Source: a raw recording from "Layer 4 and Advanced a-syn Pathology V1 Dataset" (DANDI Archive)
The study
Alpha-synuclein preformed fibrils, which seed Lewy-like aggregates, were injected into mouse primary visual cortex (V1), and neuronal calcium was imaged there in vivo: in layer 4 at 3-6 months after injection, and in other mice at an advanced stage.

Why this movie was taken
It is one of many runs collected to follow V1 activity. Live Scnn1a-Cre:GCaMP8s mouse 1805, 4 months after injection; the file does not say whether it got fibrils or was a control. GCaMP8s, targeted mainly to layer 4 excitatory neurons, brightens when they fire; it does not label aggregates. Two-photon, one plane, 10 frames/s. Left: fluorescence, fixed contrast. Right: same field, dF/F against each pixel's 30th percentile in this clip, 0% (black) to +125% (white); fine speckle is noise, embossed edges are motion. The run is labelled DG, read as drifting gratings; stimulus times are not stored. The clip is 59.6 s, 150 frames, each averaging 4 raw frames (358-957 of 1500), so brief events are blurred. Frames were rigidly aligned and smoothed; no bleaching correction. Scale not recorded; the picture may be rotated or mirrored.

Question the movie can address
Which cells change in brightness during the run, when, and are the changes shared or separate?

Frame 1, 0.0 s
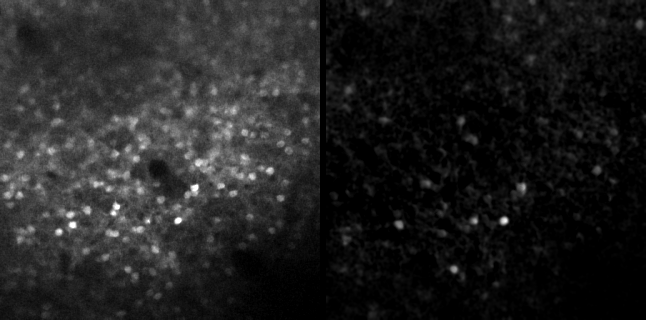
The system is a sheet of layer 4 excitatory neurons in mouse V1, the main cortical recipients of visual input from the thalamus. In mouse V1 generally, these cells receive tuned thalamic excitation that similarly tuned local excitation amplifies (PMC5199194), while inhibitory interneurons restrain them; many prefer particular grating orientations or directions, so one stimulus usually drives only a subset. When a cell spikes, calcium enters through voltage-gated channels and binds GCaMP8s, which brightens, then dims as calcium is pumped out and buffered. More than two hundred small, round labelled somata crowd an oblique band, probably where the image plane best meets layer 4, and the dark, cell-free gap among them is probably a blood vessel.

The run asks which neurons fire, and whether together or separately. Alpha-synuclein aggregates could alter such activity, but this animal's treatment is unknown and the aggregates are unlabelled.

At this moment the network is sparsely active. A handful of scattered somata stand above their own baselines, most strongly one below the vessel, while most neighbours stay near theirs. Several somata that are bright in raw fluorescence show little dF/F, so their brightness probably reflects indicator level or resting calcium more than current firing. One frame cannot tell whether the active cells are rising or decaying, or whether a grating is on.

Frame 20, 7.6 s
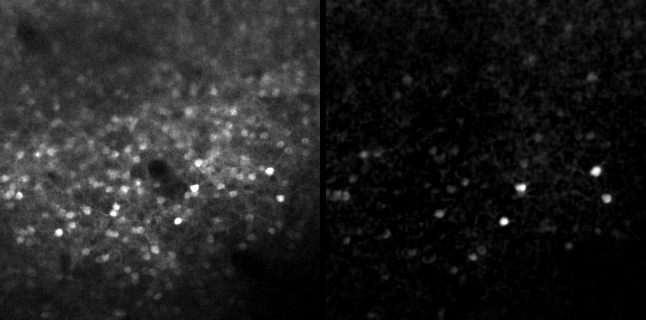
Different layer 4 neurons rise and fall on their own schedules, so activity passes among small, changing subsets instead of sweeping the sheet together. The soma below the vessel stays well above its baseline at every moment sampled. GCaMP8s generally decays within about a second after brief firing, so this cell is probably spiking repeatedly, though slow calcium clearance could contribute.

A lower neuron peaks within the first half second or so, then fades unevenly to near baseline by 7.6 s, and a soma above the vessel peaks near 2.4 s. Meanwhile, two nearby neurons at the far edge of the cell band rise briefly near 3.6 s, then climb from about 6.4 s and are now both strong. The cell beside the vessel brightens near 2.4 s, weakens to about half by 6 s, and rises again, which suggests separate bouts of firing. That the edge pair rises together twice could reflect shared input or similar tuning, but so few coincidences cannot establish either.

At 5.6 s the whole field dims by about 14%, then recovers by 6.8 s, in and outside the band alike and with fine structure still sharp, so focus drift is unlikely. A change in illumination or light collection, or very widespread neuropil activity, remains possible. Without stimulus times, grating-driven and spontaneous firing remain indistinguishable.

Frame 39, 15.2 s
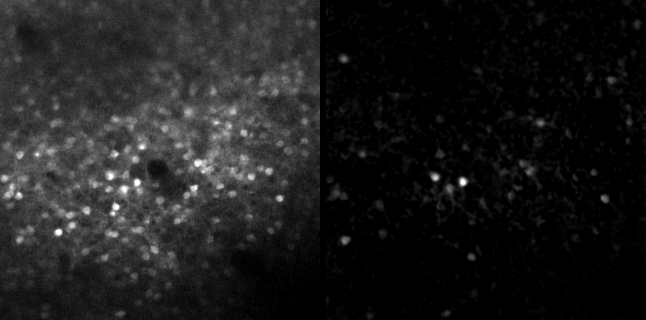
The active subset turns over. By 10 s the soma below the vessel and both edge cells have lost most of their signal, while the cell beside the vessel has fallen to about half. The last of these and the lower edge cell then fire again near 10.8 s before the sheet goes fairly quiet at 12.8 s. The soma below the vessel stays near baseline after 14 s, so its earlier high signal was a long firing bout rather than a permanent state of raised calcium.

By 14 s a different group is firing: a tight cluster across the vessel and isolated cells at the far end of the band. Within the cluster, one neuron stays strong to 15.2 s while an adjacent cell fades and another climbs, so even close neighbours only partly share timing. Several of these cells also rose moderately at 11.2–11.6 s, suggesting a recurring input. The lower edge cell rebounds at both 10.8 and 14 s, while its partner rises only weakly, which weakens the case for common drive.

From 13.2 to 14 s the diffuse signal holds or rises inside the cell band while it falls outside it, so this rise is probably partly neuropil activity and not a whole-field brightness change.

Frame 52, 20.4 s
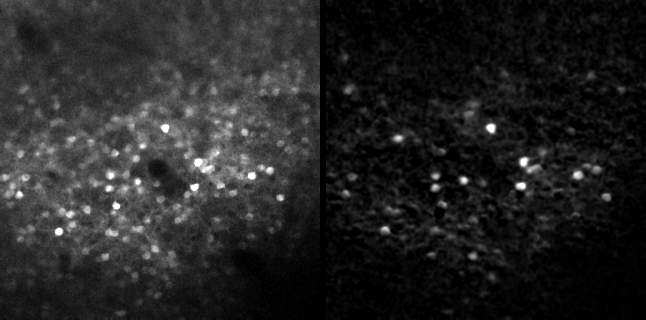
The sheet moves from a lull into its broadest recruitment so far, though most labelled neurons still stay near baseline. By 16.8 s the cluster active at 15.2 s has mostly faded, while an isolated neuron at the band's far end peaks. From 17.6 s two neurons flanking the vessel on the side opposite that cluster climb and stay high. At 18.8 s a soma beyond the vessel and another farther along the band join. The first keeps climbing to 20.4 s, probably through sustained firing, while the second peaks near 19.6 s.

One cluster neuron near the vessel stays raised throughout; its neighbour fades, then fires again by 19.6 s. Overlapping episodes with different onsets and peaks suggest a shared drive, perhaps a grating or arousal, filtered by each cell's tuning and local inhibition. Embossed edges at 18.8 and 20.4 s indicate tissue motion, so faint changes are doubtful, but compact somata that stay bright across several samples are better explained by calcium.

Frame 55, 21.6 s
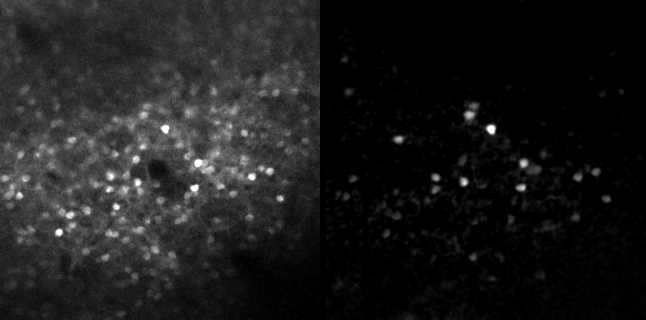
The broad recruitment is now being reshuffled, cell by cell. The soma beyond the vessel holds near the top of the dF/F range throughout. Since GCaMP8s usually clears within about a second, that probably means it is still spiking, although display saturation could hide a small decline.

A cell farther along the band loses about half its signal from 20.4 to 21.6 s, so its firing has probably slowed. The two strong neurons flanking the vessel also look dimmer, but the whole field dims with them; relative to it they barely change, so they are probably still active. Meanwhile, two adjoining somata near the sustained one climb steadily, the larger becoming clearly active by 21.6 s, so new cells join as another drops out. That handover argues against one drive switching everything off together, though differently tuned cells could still follow a common input.

A neuron beside the vessel dips at 20.8–21.2 s and recovers as the field is still dimming, so renewed firing is likelier than a brightness change. The diffuse fall reaches beyond the cell band in nearly the same proportion and leaves the tissue sharp, so it need not mean quieter neuropil and is not explained by lost focus.

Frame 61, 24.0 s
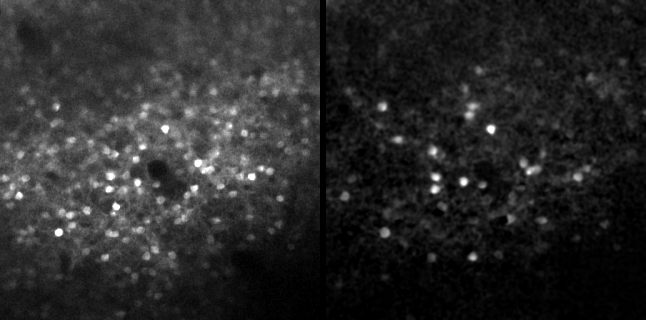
Firing keeps passing from one side of the vessel to the other, while a few neurons stay active throughout. On the side opposite the fading pair of flanking neurons, two adjacent somata that were already moderately active climb again almost together and are strong by 22.8 s, probably through shared input or coincident tuning. A neighbour starts rising near 22.8 s, and an isolated cell farther out near 23.2 s; both are clearly active by 24.0 s. This stepwise recruitment argues against one synchronous burst.

Across the vessel, one of the previously strong neurons falls nearly to baseline and the other dims, yet a cell touching the latter brightens, so neighbours there again diverge. The soma beyond the vessel remains near the top of the range and the two beside it stay moderate, consistent with continued spiking.

From 22.8 s the whole field brightens, by about a sixth, including outside the cell band. Fine structure brightens in step and stays sharp, so a focus shift is unlikely; illumination, light collection or widespread neuropil activity could each contribute. Only the compact, cell-specific changes are secure.

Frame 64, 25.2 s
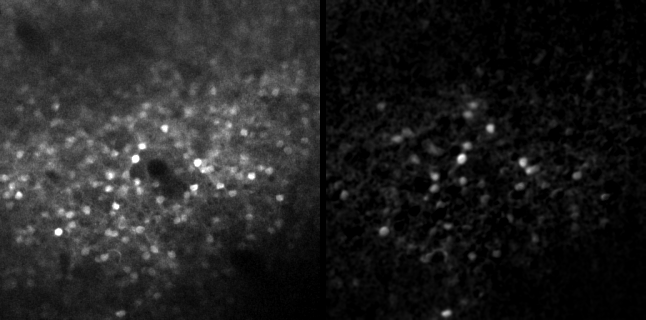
Firing hands over again, this time between near neighbours. Two adjoining neurons beside the vessel, between the long-active soma and the fading pair, begin to rise at 24.4 s. One peaks near 24.8 s and is already dimming as the other becomes the strongest cell in the sheet at 25.2 s, so they may share input but follow different time courses.

Most previously active cells decline. The long-active soma dims clearly after 24.4 s, ending its plateau probably because spiking has slowed. The two adjacent somata that rose together also fall together, which strengthens the case for shared drive or tuning, while the isolated outlying cell drops nearly to baseline. Across the vessel, one cluster neuron brightens and holds as the cell touching it dims slightly.

The diffuse signal also fades, including outside the band, and fine embossing at 25.2 s marks a small sideways shift, so the declines look somewhat steeper than they are. They remain once the common fading is allowed for, and compact neighbours changing in opposite directions need cell-specific calcium changes.

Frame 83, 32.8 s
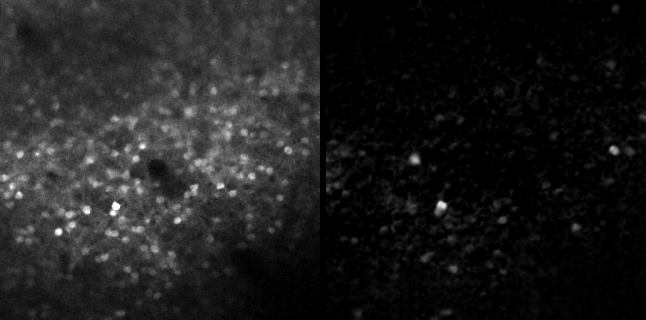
The subset that dominated at 25.2 s is retired and replaced. The two adjoining neurons beside the vessel are both strong at 26.4 s, the upper having risen again, then fade together and are almost gone by 30.4 s. The cluster neuron across the vessel fades over the same few seconds. Their joint decline strengthens the case for partly shared drive.

By 28.8 s other neurons take over, including cells at the band's near edge and the soma below the vessel, which peaks near 29.2 s. These are mostly weak by 32.8 s. An isolated neuron at some distance from the vessel, faintly active earlier, climbs through 32.8 s, probably by sustained firing. Two touching somata below the vessel are quiet at 30.4 s and both bright by 31.6 s; one then becomes the sheet's strongest cell as its partner dims, so common onset does not fix firing duration. A far-end neuron also becomes strong.

The whole field is about a tenth dimmer from 29.6 to 30.4 s, then recovers, even outside the band. The tissue stays sharp, so this is not a loss of focus, but the lower level may push weak firing out of sight, so the lull at 30.4 s is exaggerated.

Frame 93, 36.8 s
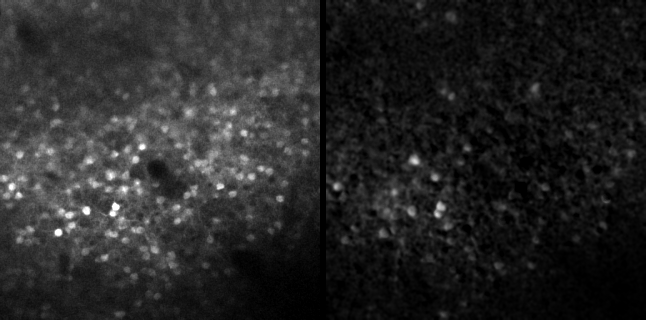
Sustained firing in a few neurons now coexists with brief recruitment around them. The isolated neuron stays raised throughout, extending an episode of several seconds that probably reflects repeated spiking. The stronger cell of the touching pair also persists, while its partner stays weaker until it brightens again and nearly matches it at 36.8 s. That suggests renewed firing, and shows again that their coupling is only partial.

The far-end neuron fades by 34.8 s as activity builds near the pair. An adjacent soma emerges from 34.0 s and is still active, though weaker in between, while another flares at 34.4 s and dims by 36.8 s. A faint patch around these cells may be local neuropil or out-of-focus neurons. A soma at the band's near edge is clearly active only at 36.8 s.

Several scattered cells, including one below the vessel, appear at 35.6–36.0 s and then vanish. Embossing shows a small sideways shift then, but these somata still rise and fall within about a second when followed in register against their own surroundings. A brief, shared drive to a scattered subset is therefore the better reading, although faint newcomers remain doubtful.

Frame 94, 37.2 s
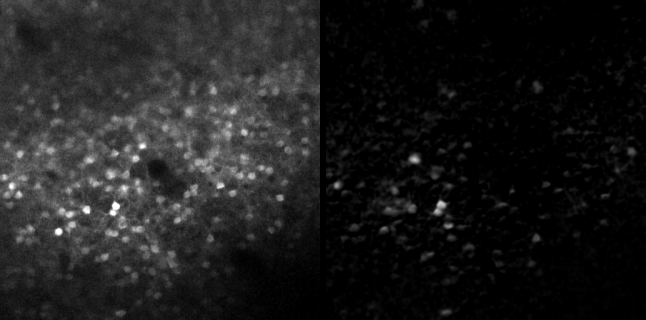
The same few neurons remain active while the whole picture dims and shifts slightly sideways. In 0.4 s the diffuse signal falls across the field by about a tenth, equally outside the cell band, and many somata become thin crescents. The tissue stays sharp, so this is neither lost focus nor, on its own, evidence of sudden silencing of the network. A change in illumination or light collection would do it, and widespread neuropil quieting could add to it; the crescents come from a lateral shift of well under a soma's width.

Against that falling background, the touching pair below the vessel stays strong, with the two cells still nearly matched, and the isolated neuron holds its signal. Their persistence supports continued spiking, or calcium not yet cleared from recent spikes. The near-edge soma, clear at 36.8 s, also persists, and its small loss matches the field-wide dimming.

A neuron between the isolated cell and the pair dims sharply, and the soma beside the pair fades too. Both fall by more than the field does, so their firing has probably slowed. The bright crescent just below the pair is doubtful as new firing.

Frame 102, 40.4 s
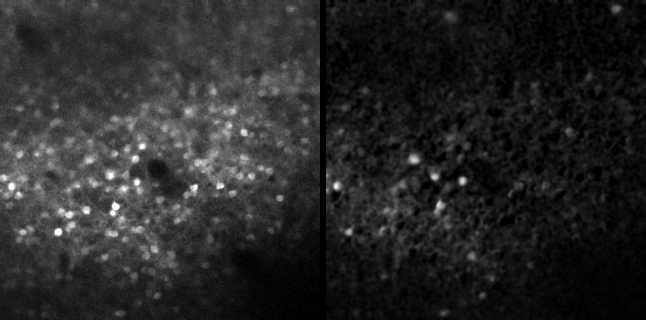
The pair's long bout is ending as new neurons take over. At 37.6 s the whole field is at its dimmest, about a fifth below usual, yet the tissue is sharp; the isolated neuron and the touching pair still stand out, which supports continued spiking, and weaker cells may merely be hidden. By 40.0 s both pair members have weakened relative to 37.2 s although the diffuse level has risen, so their firing has probably slowed. At 40.4 s the lower partner is the fainter.

Two neurons between the isolated cell and the vessel are recruited. One is clear at 38.4 s, weakens, then fires strongly with the other at 40.0–40.4 s, and both somata brighten in raw fluorescence too. Shared input could explain the late rise, but not the first cell's earlier bout. The near-edge soma recovers strongly only at 40.4 s, and an outlying cell beyond the band appears by 39.6 s.

The diffuse level also recovers outside the band, so a return of overall brightness lifts every cell a little, but it would not select so few, and the recruits still rise once it is allowed for.

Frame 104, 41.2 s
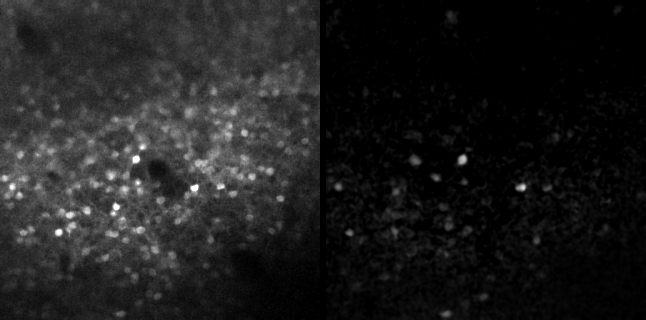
Firing shifts to neurons on both sides of the vessel as the previous group winds down. A soma beside the vessel, near baseline at 40.4 s, is the strongest cell by 40.8 s and stays strong at 41.2 s. Across the vessel, another soma rises more gradually, becoming moderate at 40.8 s and very bright at 41.2 s. Both brighten in raw fluorescence while the diffuse signal falls, so a field-wide brightness change cannot explain them. Their near-coincident onset could reflect shared input, with different spike counts or timing shaping each rise.

The isolated neuron, the touching pair and the near-edge soma all dim. Of the two neurons recruited at 40.0 s, the one nearer the vessel fades faster, so their late firing was only partly shared. Each of these losses exceeds the dimming of the field as a whole, so slower spiking and calcium clearance probably explain most of it.

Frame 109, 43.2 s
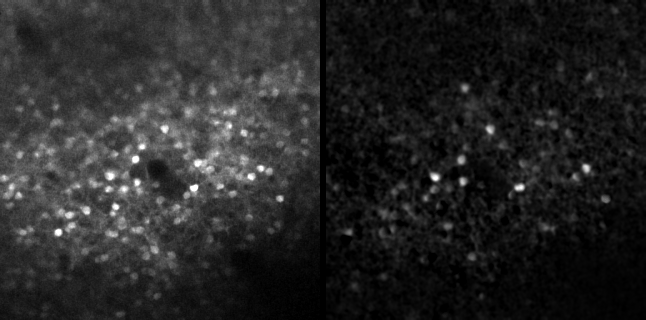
Firing spreads stepwise from the two neurons flanking the vessel to a new, scattered subset. The neuron across the vessel stays among the strongest cells throughout, with a brief dip near 42.4 s, probably through repeated spiking, while its counterpart declines gradually to a moderate level. The two started together but now diverge, so any shared input did not set how long each fires.

Beside the declining cell, two neighbours climb from weak signals at 41.2 s, and the outer one is among the brightest by 43.2 s. A soma above the vessel and another at the far end rise from faint starts to strong signals. In contrast, a soma below the vessel appears at 42.0 s and is fading by 43.2 s, suggesting a shorter bout.

From 42.8 s the whole field brightens, well outside the band too, with the tissue still sharp, so overall brightness may inflate faint additions. The main recruits rise far more than the field does, however, and other cells dim against it, which supports genuine cell-specific calcium changes.

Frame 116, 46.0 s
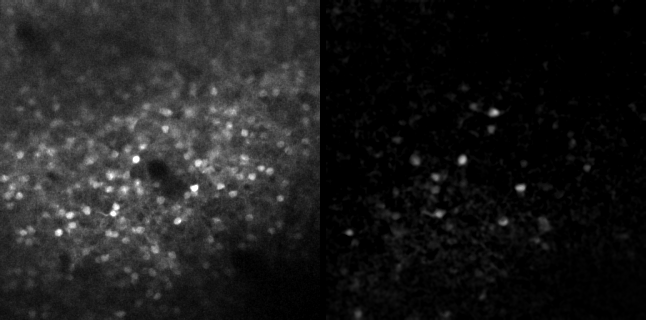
The two neurons flanking the vessel outlast a recruitment that peaks near 44.0 s and then unravels. The cell that had been declining brightens again from 43.6 s and is still strong at 45.2 s, so it has probably resumed firing. Its counterpart stays high over the same period, which makes partly shared drive more plausible again.

Other bouts are shorter. A neuron at one end of the band jumps from weak to very bright by 43.6 s, then fades after 44.8 s, and a soma well below the vessel peaks near 44.0 s. The two recruited neighbours dim by 44.8 s, just as another cell beside the outer one rises nearly to match it.

At 46.0 s the whole field dims by about a tenth without losing sharpness. The flanking cells weaken by no more than that between 45.6 and 46.0 s, so both are probably still active, at a lower level than at 45.2 s. Two neurons with thin processes, probably dendrites, now stand out, one above the vessel from 45.6 s and one below. Since the plane looks unchanged, new firing is the likelier explanation.

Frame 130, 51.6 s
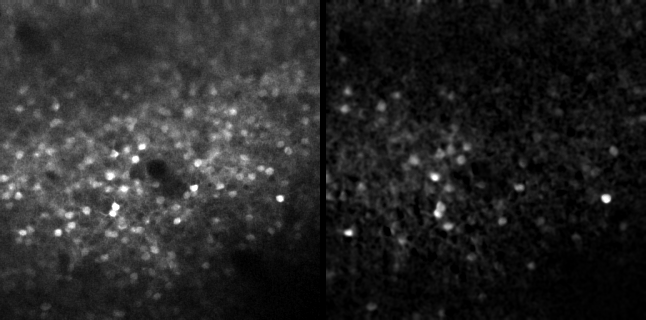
The layer 4 sheet drops to a low point near 49.6 s, then recruits a partly familiar subset. The two neurons flanking the vessel decline unevenly to weak or moderate signals, so their long bouts are probably ending. The soma below the vessel that led the opening seconds fires again and is the strongest cell at 49.2 s, then fades.

The neuron with the process below the vessel appears to be the lower member of the touching pair. It is bright alone at 46.8 s, its partner joins by 47.6–48.0 s, both weaken by 49.6 s, the lower fires first again at 50.4 s, and both are strong at 51.6 s. Repeated co-activation suggests shared drive, but the lower cell's solo bouts and the unequal amplitudes keep the coupling partial. Two neurons at the band's far edge flare near 48.0 s, the outer one more strongly; both fade, but only the other rebounds strongly at 51.6 s.

A soma beside the vessel, silent at 49.6 s, climbs through 50.8 s to become one of the brightest, alongside a revived near-edge neuron. The field as a whole brightens by about a sixth, which may inflate the fainter recruits, but these strong somata rise far more and also brighten in raw fluorescence.

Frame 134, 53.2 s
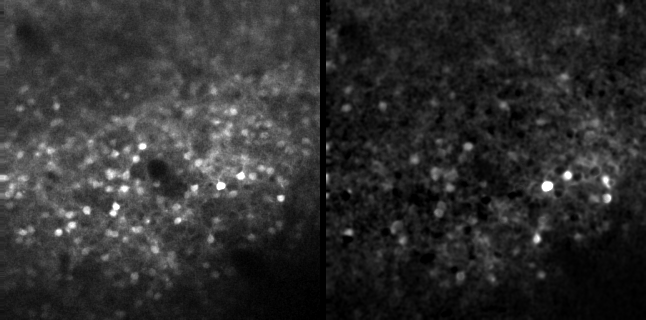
Firing jumps to the far side of the vessel as the group active at 51.6 s winds down. Two nearby neurons between the vessel and the band's far edge, weak to moderate at 52.4 s, climb almost together. The larger is very bright by 52.8 s, and its neighbour keeps rising to 53.2 s. Both brighten in raw fluorescence too, so they are probably spiking strongly, perhaps on shared input with different strength. At 53.2 s a far-edge soma and another below the two also become clearly active, while the far-edge neuron already active at 51.6 s begins to dim.

On the opposite side, the near-edge neuron fades by 52.4 s and the touching pair declines together to a weak signal. A soma above the vessel peaks near 52.4 s, then dims.

A haze gathers around the new group, with silent somata as dark gaps. By 53.2 s the tissue there is about a fifth above its usual level, against less than a tenth on the opposite side of the band, which suggests local neuropil activity. Movement may contribute, since fine structure begins to degrade at 53.2 s.

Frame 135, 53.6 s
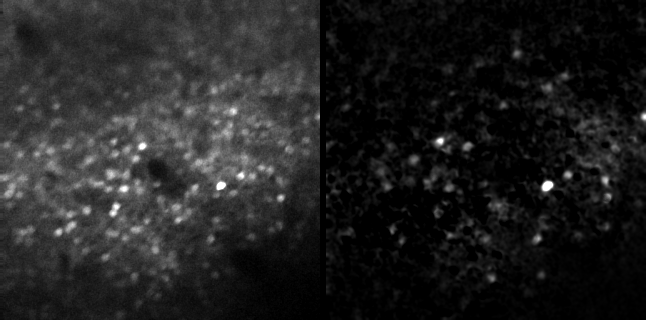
The larger of the two newly active neurons keeps its signal near the top of the dF/F range while the tissue moves quickly beneath the microscope. In this 0.4 s sample somata are drawn out along one oblique direction and fine structure loses about a third of its contrast, the mark of rapid sideways movement and not of defocus or sudden network silence. Such movement often accompanies running or arousal, which this recording does not report. The larger neuron stays just as bright in raw fluorescence, which supports continued spiking or calcium not yet cleared.

Its neighbour dims to a moderate level. The two therefore diverge after their shared onset, although the smear exaggerates that loss and the fading of both far-edge cells. The diffuse level falls outside the cell band too, but haze persists on that side of the vessel against the darker background, which modestly strengthens the case for local neuropil activity.

A compact soma on the opposite side, above the vessel, turns bright, as does a spot at the field's edge. Both could be new firing, but with such movement either may simply have entered the plane.

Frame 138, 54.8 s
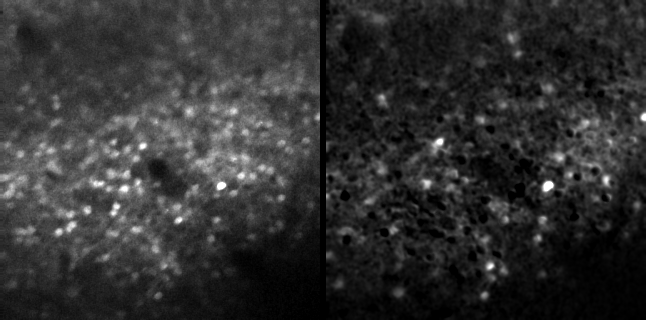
A few neurons keep firing through the movement while one new site is recruited. The larger neuron stays near the top of the dF/F range, slightly lower at 54.8 s, and is probably still spiking, as its calcium should otherwise have begun to clear. The compact soma above the vessel also remains bright, most strongly at 54.0–54.4 s and slightly weaker by 54.8 s. It stays up in the sharper samples between the smeared ones, which makes genuine firing more likely than a brief slip into the plane, though a lasting shift of plane is not excluded. The spot at the field's edge persists too, though it is cut off by the border.

The larger neuron's neighbour and the far-edge cell that led at 51.6 s keep fading even in the sharp samples, so their firing has probably slowed. Well below the vessel, a soma emerges at 54.4 s and stays bright at 54.8 s, when another appears beyond it. The soma below the larger neuron peaks near 54.0 s, then fades, so these bouts remain separate.

At 54.8 s the whole field brightens by about a sixth and the tissue smears sideways again, leaving many somata as dark gaps. The haze is strongest on the larger neuron's side of the band, where local neuropil activity may add to it. The far-edge rebound there is therefore uncertain.

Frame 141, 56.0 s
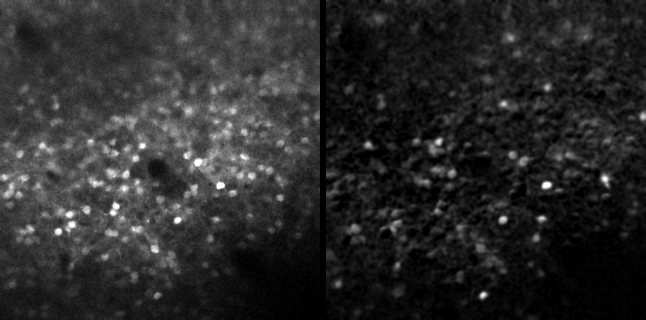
Several neurons hold their signal as the tissue steadies, which makes their firing more convincing. The larger neuron stays near the top of the dF/F range, so it is probably still spiking. The far-edge soma, uncertain at 54.8 s, strengthens from 55.2 s along with a short tail, probably its proximal dendrite, supporting a real rebound.

Well below the vessel, firing passes between neighbours: the soma bright at 54.8 s fades by 55.2 s as the one beyond it becomes strong and stays so. Above the larger neuron, two separate somata rise together, peak near 55.6 s and begin to dim together, possibly on shared input. A neuron below the vessel builds from 55.2 s and persists. The compact soma above the vessel weakens.

Somata regain sharp outlines in raw fluorescence while the dark gaps and most of the haze vanish, although the overall level stays high. The gaps at 54.8 s therefore came mainly from sideways smearing, which blends dark and bright tissue, more than from neuropil activity. Embossing at 56.0 s leaves the fainter newcomers doubtful.

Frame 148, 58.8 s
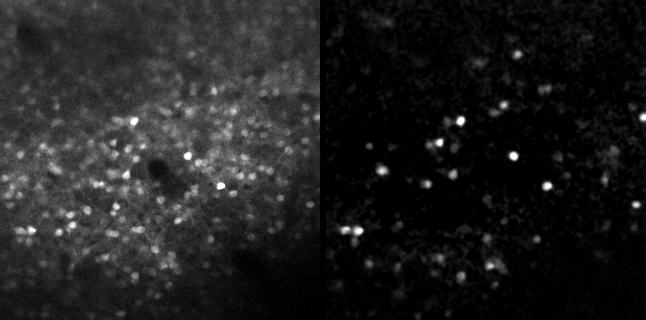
A widely scattered group of layer 4 neurons switches on as the previous firing winds down. By 56.8 s most earlier somata, including those below the vessel, have faded into a patchy haze. From 57.2 s a soma beside the vessel and several others rise, and by 57.6 s two adjoining cells at the band's opposite end and several somata between them are active with it; the compact soma above the vessel also fires again. Their near-coincident onset suggests shared drive, perhaps a grating or arousal. In other work, locomotion raises visual responses of layer 4 excitatory cells (PMC5030095), so a bout of movement is one possible source, though none is recorded here. Embossing shows a small shift at 57.6 s, but the strongest somata stay compact, brighten in raw fluorescence and remain active as the diffuse signal falls, so calcium is the better explanation.

Recruitment then continues cell by cell: another soma above the vessel climbs from faint at 57.6 s to very bright by 58.4 s, and an outlying cell beyond the far edge emerges only at 58.4 s. The larger neuron stays strong throughout, probably still spiking, while the far-edge soma with the tail fades. Of the two somata above the larger neuron, only one rebounds strongly, weakening the case for common input.

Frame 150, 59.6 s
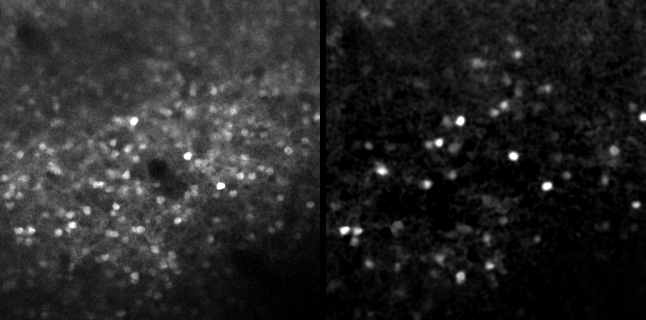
The scattered group recruited around 57.2–58.4 s mostly keeps its signal, so the clip ends during a sustained bout and not in a lull. With some twenty somata clearly raised, this is the broadest recruitment of the clip. The soma beside the vessel, the one above it and several others stay compact and near the top of the dF/F range, which probably means continued spiking.

The group is nonetheless starting to separate. Of the two adjoining cells at the band's end, one stays very bright while its partner dims clearly by 59.6 s. Another neuron near the vessel and an outlying soma above the band also fade gradually. These losses occur as the field brightens at 59.6 s with the tissue sharp, so a general brightness change cannot explain them; slower spiking with calcium clearance probably does. A small minority of somata stay fainter than before the movement at 53.6 s, so the plane may have shifted slightly, and newcomers that were faint until then are less certain than cells seen firing earlier.

Across the clip, shared onsets recur but durations differ cell by cell, consistent with common drive filtered through individual tuning and inhibition. Without stimulus times or known treatment, neither gratings nor alpha-synuclein can be assigned as the cause.

